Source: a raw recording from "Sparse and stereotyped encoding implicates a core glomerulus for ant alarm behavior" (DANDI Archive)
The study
The authors image odour-evoked calcium responses in the antennal lobe, the first smell centre of the brain, of living clonal raider ants (Ooceraea biroi). They ask how alarm pheromones are represented across its glomeruli and how alike this is between individuals. Ants received alarm pheromones, general odorants or paraffin oil (negative control).

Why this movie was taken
It is one of many recordings, from the unilateral alarm pheromone series; nobody chose it for what it shows. A worker 92-99 days into adulthood expresses GCaMP6s in olfactory sensory neurons (ObirOrco-QF2, 15xQUAS-GCaMP6s; the line also carries ie1-DsRed). The alarm pheromone 4-methyl-3-hexanol (48%) is given from 2.3 to 7.3 s. Right lobe; up is lateral, right is anterior, though the picture may be rotated or mirrored. Left: fluorescence. Right: largest dF/F among planes against the first two volumes, black 0% or less to white +179%; falls are not shown, and movement or depth drift can cause speckle, patches or bright edges. Maximum projection of 8 of 33 planes (35-140 µm deep, 15 µm apart), so depth is lost; sideways shifts cancelled, bleaching not corrected. 40 volumes, about 1.2 s apart, 0-47.18 s; 0.385 µm per pixel.

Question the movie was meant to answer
Does fluorescence in the antennal lobe change around the odour pulse, and if so where, when and for how long?

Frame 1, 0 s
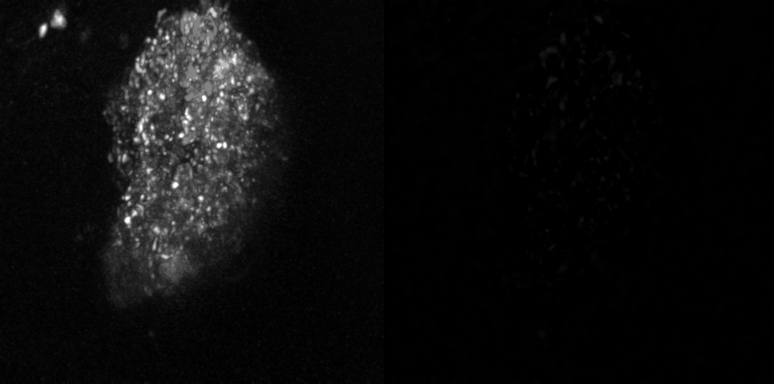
The antennal lobe is at rest, awaiting odour that arrives at 2.3 s. It is the first relay for smell: olfactory sensory neurons in the antenna send axons here, and those sharing a receptor generally converge on one glomerulus, where they synapse with projection neurons and local interneurons. Clonal raider ants have about 500 glomeruli, an expansion linked to their large odorant receptor family. GCaMP6s is driven by the promoter of Orco, the obligate co-receptor, so it reports calcium in the sensory axons and terminals, the lobe's input rather than its output.

When 4-methyl-3-hexanol opens receptor-Orco channels, matching neurons should fire and calcium should enter their terminals. The test is whether this lights a few glomeruli or many, and for how long.

For now the axons show only resting fluorescence, which fills the lobe as a dense neuropil, with some smooth rounded patches near one end that are probably glomeruli. The many bright puncta may be axonal swellings or accumulated indicator, or autofluorescent granules in this old worker; they do not by themselves show activity. The dF/F map is almost empty, as expected since this volume helps define the baseline, and its faint flecks and crescents probably reflect noise or slight movement.

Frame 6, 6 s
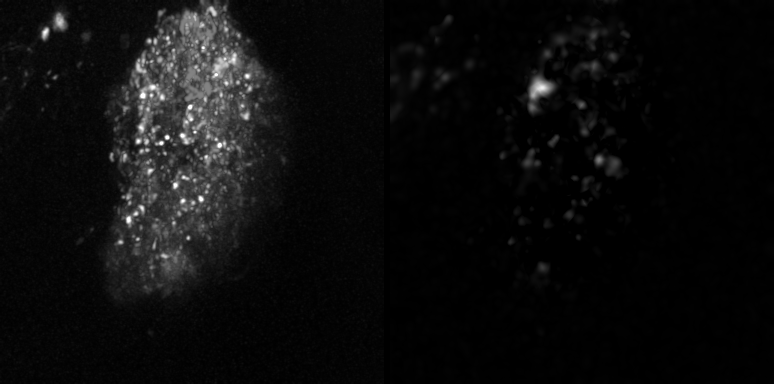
Two compact sites stand out 3.7 s after the odour was due to start, but the weaker one is the better candidate for an olfactory response. Near the lobe's middle, the sensory terminals of a glomerulus-sized patch brighten by about a quarter, where nothing had risen at 2 to 5 s. If this is a response, the alcohol is exciting neurons of one receptor type, whose converging axons admit calcium through voltage-gated channels as spikes arrive. The lag probably combines odour delivery, calcium build-up and slow volume sampling; in related work on this ant, responses were typically not detected in the first five volumes (PMC11265976).

The stronger patch, on the flank near the lateral end, averages almost 90% but is harder to trust. It was already raised with the scattered speckle at 2 to 4 s, sank with it at 5 s, and returns with it now as an arc of bright puncta appears at the same spot in the resting fluorescence. New puncta beyond the flank also suggest that the brain moved and carried labelled tissue into the sampled depths. In a repeat trial of this odour in the same ant, that spot switches on and off between volumes, so movement probably supplies much of it, though some true calcium is possible.

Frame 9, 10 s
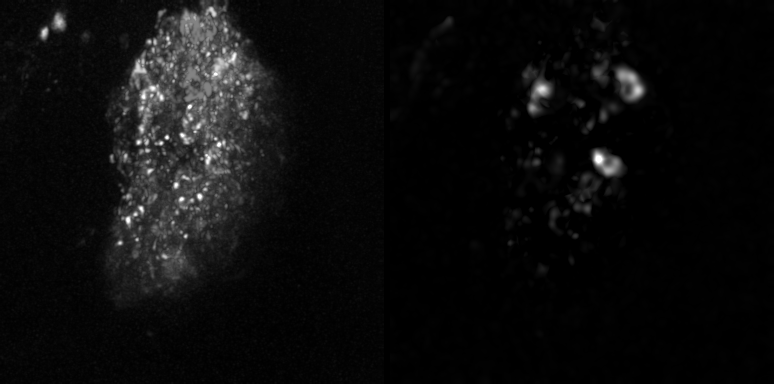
Two glomerulus-sized sites now carry the clearest odour response, each on its own time course. Near the lobe's middle, calcium in the sensory terminals has climbed in every volume, from about 27% at 6 s to 92% at 10 s. A second site, on the anterior flank opposite the doubtful patch, is barely visible at 7 s, clear at 8 s and also about 93% by 10 s, although the pulse ended at 7.3 s. Lingering vapour, slow delivery or receptors with different sensitivity could stagger them.

Both sites form rims around a dim core. In honeybees, sensory axon branches keep mainly to the outer region of a glomerulus (PMC4148592), so the shape probably marks where the labelled terminals lie. Their stable shapes and steady climb while the speckle flickers argue against movement.

The first flank patch behaves differently: it jumps to about 116% at 8 s and drops to 72% at 10 s, as the speckle rises and falls. That looks more like tissue rocking through the sampled depths than calcium clearance, so it cannot be counted as a secure response. A faint crescent toward the medial end appears at 10 s, close to a site that brightened more clearly in a repeat trial, so a weak third input is possible. Most of the lobe stays quiet, so detectable input is sparse.

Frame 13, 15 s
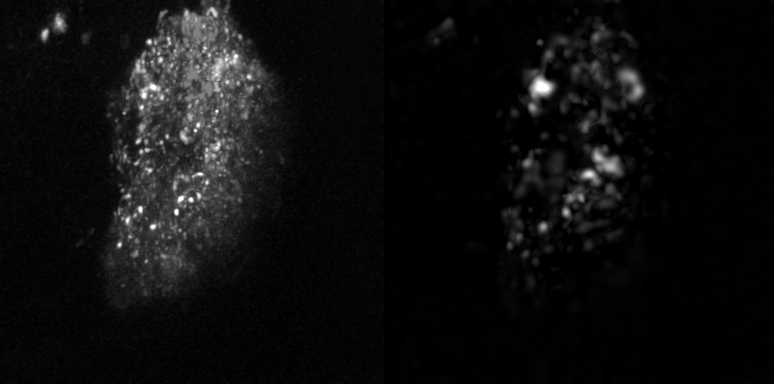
Calcium stays high in the terminals of both well-supported glomeruli more than 7 s after the pulse should have ended. The ring-shaped site on the anterior flank peaks near 11 s at about 100% and has eased to about 76% by 13 to 15 s. The site near the lobe's middle keeps building and peaks near 13 s, also at about 100%. GCaMP6s usually decays faster than this, so the sensory neurons probably keep firing, driven by residual vapour or slow receptor shut-off, though slow calcium clearance could add to this. A repeat trial in the same ant shows similarly prolonged signals at both sites, so the persistence is not peculiar to this run.

The posterior flank patch follows an uneven course instead, strong at 11 s, weaker at 13 s and bright again at 15 s. These swings largely accompany the speckle, which points to movement rather than a second response.

At 15 s the speckle breaks out across the lobe and different puncta, including a small ring, appear in the resting fluorescence. The tissue has probably shifted in depth. The middle site's sudden weakening and altered shape are therefore unreliable, and the new spot beside it is not yet evidence of recruitment.

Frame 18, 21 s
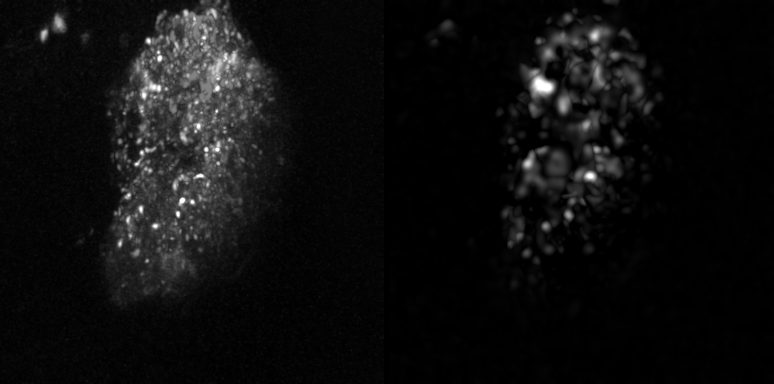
The sensory terminals of the ring-shaped and middle glomeruli are now clearing calcium, slowly and from a level still raised almost 9 s after the scheduled odour end. At 16 s the speckle clears and the middle site regains its compact form at about 90%, so its apparent weakening at 15 s was largely displacement. The spot beside it vanishes at 16 s and returns at 17 s, which argues against recruitment.

From 17 s the speckle stays, along with the same rounded patches seen at 15 s. Many sites switching together in one volume, then keeping nearly fixed shapes, suggests that the brain has settled at another depth and brought different glomeruli and puncta into the sampled planes.

Against this background the ring-shaped site still declines smoothly, from about 66% at 16 s to 44% at 21 s, passing half its peak near 19 s while its outer arc stays recognisable. A fading signal in a recognisable glomerulus fits falling calcium, as firing wanes, although the shift probably exaggerates the drop. The middle site halves over the same period but also loses its outline, so its decline is less certain. The posterior flank patch stays strong and brightens whenever the speckle does, as displaced tissue would.

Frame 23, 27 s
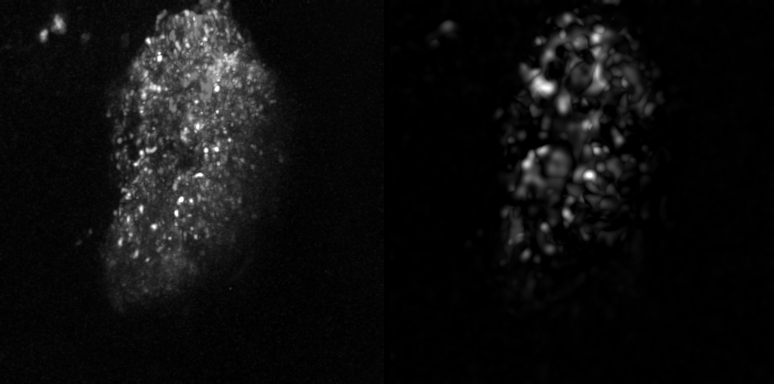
The sensory terminals show no new odour response, but the ring-shaped glomerulus is still completing its slow decline beneath a displaced brain. Its outer arc dims gradually from about 44% at 21 s to 31% at 27 s, almost 20 s after the scheduled odour end. Such steady loss at one site, while most surrounding patches hold, fits calcium clearing as firing wanes, though some further displacement may contribute. The middle glomerulus has almost sunk into the speckle around it.

Elsewhere the map keeps nearly the same mosaic of rounded patches from 21 to 27 s. GCaMP6s should have tracked a fading response over that time, so a pattern this fixed suggests glomeruli and puncta held at a new depth.

The posterior flank patch flickers without a steady fall, and bright puncta overlie it in the resting fluorescence, so displaced tissue explains it better than lasting calcium. The bright spot near mid-lobe likewise coincides with a bright punctum. The large rounded patches beside it wax and wane, dimming at 25 s and recovering at 27 s, which looks more like small shifts than renewed firing.

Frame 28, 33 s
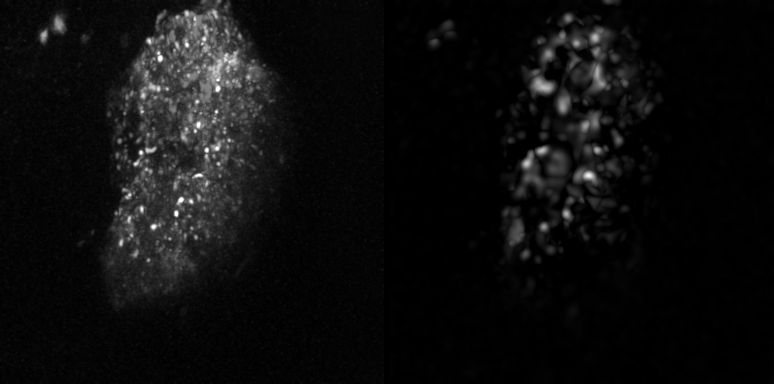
The sensory terminals show no new response, and the last recognisable trace of the ring-shaped glomerulus sinks into the surrounding speckle at about 28 to 30 s, more than 20 s after the scheduled odour end. Calcium has probably returned close to rest there, though the displaced brain could hide a small remainder.

The lobe mostly holds the displaced state it entered at 17 s. The rounded patches and bright spot near mid-lobe keep their shapes and nearly their brightness from 27 to 33 s, which fits glomeruli and puncta held at another depth better than calcium awaiting clearance.

At the lateral end, an arc brightens at 28 s, nearly disappears at 29 s, returns at 30 s and is gone again by 31 s. GCaMP6s decays too slowly to make repeated firing the simplest explanation, so the tissue is probably rocking between two positions, perhaps through body or muscle movements sampled once per volume.

The posterior flank patch brightens with the arc and ends dimmer at 33 s than at 27 s, as the mosaic also weakens slightly. Partial resettling explains this most simply, with bleaching or loss of residual calcium as lesser possibilities.

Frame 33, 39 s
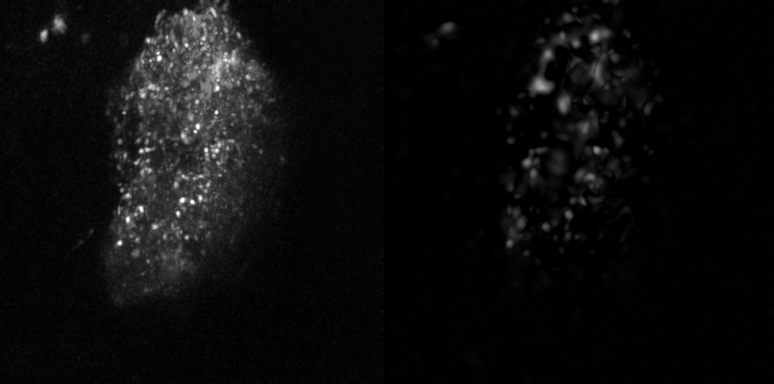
The sensory terminals still show no convincing new odour response, and by 39 s, almost 32 s after the scheduled odour end, the lobe seems to be leaving the displaced position it has mostly held since 17 s. The rounded glomerulus-like patch near mid-lobe and the bright spot beside it stay nearly fixed until 38 s, then dim together in one volume, while different puncta, including a small cluster at mid-lobe, appear in the resting fluorescence. Such a joint change fits tissue shifting, probably partly back toward its starting depth, better than many terminals clearing calcium at once.

The arc at the lateral end and the flank site brighten together at 34 s, then fade over the next few volumes. A brief spontaneous burst is possible, but the same arc appeared at 28 and 30 s, so renewed rocking is likelier. The flank site and a neighbouring oval patch outlast much of the mosaic at 39 s; whether they hold residual calcium or displaced tissue remains unclear.

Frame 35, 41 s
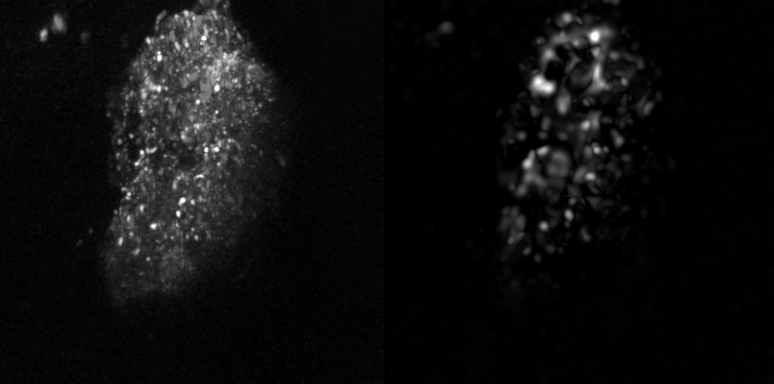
The lobe has rocked back into its displaced position, and its sensory terminals give no convincing sign of a new response almost 34 s after the scheduled odour end. The rounded glomerulus-like patch near mid-lobe, the structures beside it, the flank site and the arc at the lateral end all brighten at 40 s and mostly hold or strengthen at 41 s, in nearly the shapes they had before. The mid-lobe cluster of puncta prominent at 39 s has meanwhile dispersed. The apparent return toward the starting depth in my last note was therefore only a brief excursion.

Sensory neurons with different receptors have no obvious reason to fire together without odour, so shared movement explains this better than activity. The rounded patch now shows a slightly brighter rim, as expected if labelled terminals line a glomerulus newly brought into the sampled planes. The flank site is again strong, but because it rises with the rest, its brightness cannot be taken as lasting calcium.

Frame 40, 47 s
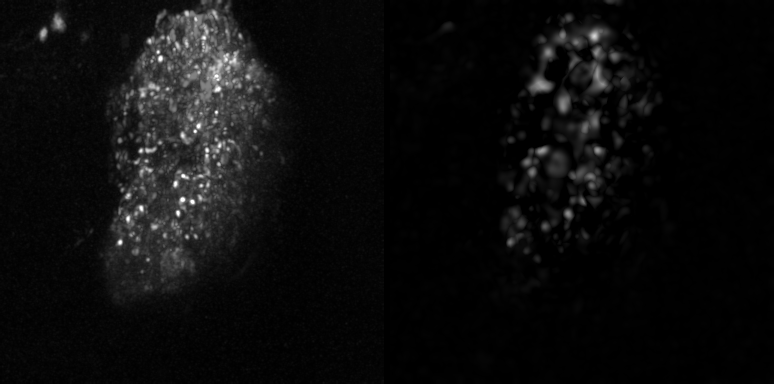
The sensory terminals show no convincing new response by the end, almost 40 s after the scheduled odour end, and the brain is moving again. From 41 to 45 s the posterior flank patch, the lateral arc and the rounded mid-lobe patch barely change in shape or brightness, whereas residual GCaMP6s signal should have declined. At 46 s the arc dims and the flank patch loses half its signal in one volume, leaving a wedge, while small curved structures appear near mid-lobe and puncta rearrange across the lobe. Calcium clearance would fade a glomerulus without redrawing it, so tissue has probably shifted in depth. Most of the map is weaker still at 47 s, perhaps through partial return toward the starting depth, though earlier returns did not last.

The firmest evidence therefore remains the early rise in two glomerulus-sized sites, one near mid-lobe and the ring on the anterior flank, which outlasted the pulse and faded slowly. The flank patch was nearly as strong at 45 s as in its first volumes, without fresh odour, so its early rise cannot be counted as a secure response. Sensory input to the lobe appears sparse, but movement could mask weaker responses.

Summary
Olfactory sensory neurons carry odour information from the antenna into antennal lobe glomeruli, where neurons sharing a receptor generally converge. Here GCaMP6s reports calcium in these sensory terminals, the lobe's input. At 0 s the terminals show only resting fluorescence. After 4-methyl-3-hexanol starts at 2.3 s, calcium rises by 6 s in one glomerulus-sized site near mid-lobe, and by 8 s in a second, ring-shaped site on the anterior flank toward the lateral end. Both reach about 100% while most of the lobe stays quiet, remain high at 16 s, nearly 9 s after the pulse should have ended, and then fade. The ring passes half its peak near 19 s and is lost in the background at about 28 to 30 s, so firing or calcium outlasts the pulse. A bright patch on the posterior flank also appears at 6 s, but it largely rises and falls with movement speckle and is nearly as bright at 45 s, so it is not a secure response. From 17 s a mosaic of nearly fixed patches dominates, appearing and fading together until 47 s. That fits a brain shifting between depths better than renewed olfactory input.

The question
Yes, at two compact sites: one near mid-lobe, rising by 6 s and peaking near 13 s, and one on the anterior flank, first faint at 7 s, clear at 8 s and peaking near 11 s. The 10 s frame shows both well, and the 16 s volume, when speckle cleared, confirms their persistence. The ring's smooth decline to about 28 s gives an approximate end, though displacement from 17 s probably exaggerates the fall and hides the middle site's course. The posterior flank patch and a faint crescent toward the medial end remain uncertain. Both main sites brightened again in another trial of this odour in the same ant, but there is no paraffin oil control here, so odour specificity is not established, and weaker or deeper responses could be missed.

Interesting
1. The two responses outlast the pulse, the ring taking until about 12 s after its scheduled end to fall by half. Residual vapour, slow receptor shut-off or slow calcium clearance could each contribute. A second trial in this ant shows a similar slow decline, so confidence in the persistence is moderate to high, in its cause low. The ring starts a volume or so after the middle site here, but in that trial they start together, so receptor sensitivity need not explain the lag. Measured vapour, shorter pulses and faster imaging would test this.

2. The mid-lobe and ring-shaped sites brighten as rims around dim cores at 10 s. Sensory terminals may concentrate in the outer region of the glomerulus, as in honeybees (PMC4148592). Moderate to low confidence, because projection through depth can distort shape. Single-plane imaging followed by co-staining of sensory axons and synapses would test it.

3. The lobe shifts repeatedly after the pulse, mainly from 15 s onward. Alarm odour might provoke struggling or muscle contraction, but spontaneous movement or slow drift is equally possible, and speckle also appeared near 2 s. Low confidence. Filming the body during pheromone and paraffin oil trials, with a calcium-insensitive marker imaged alongside, would separate these.

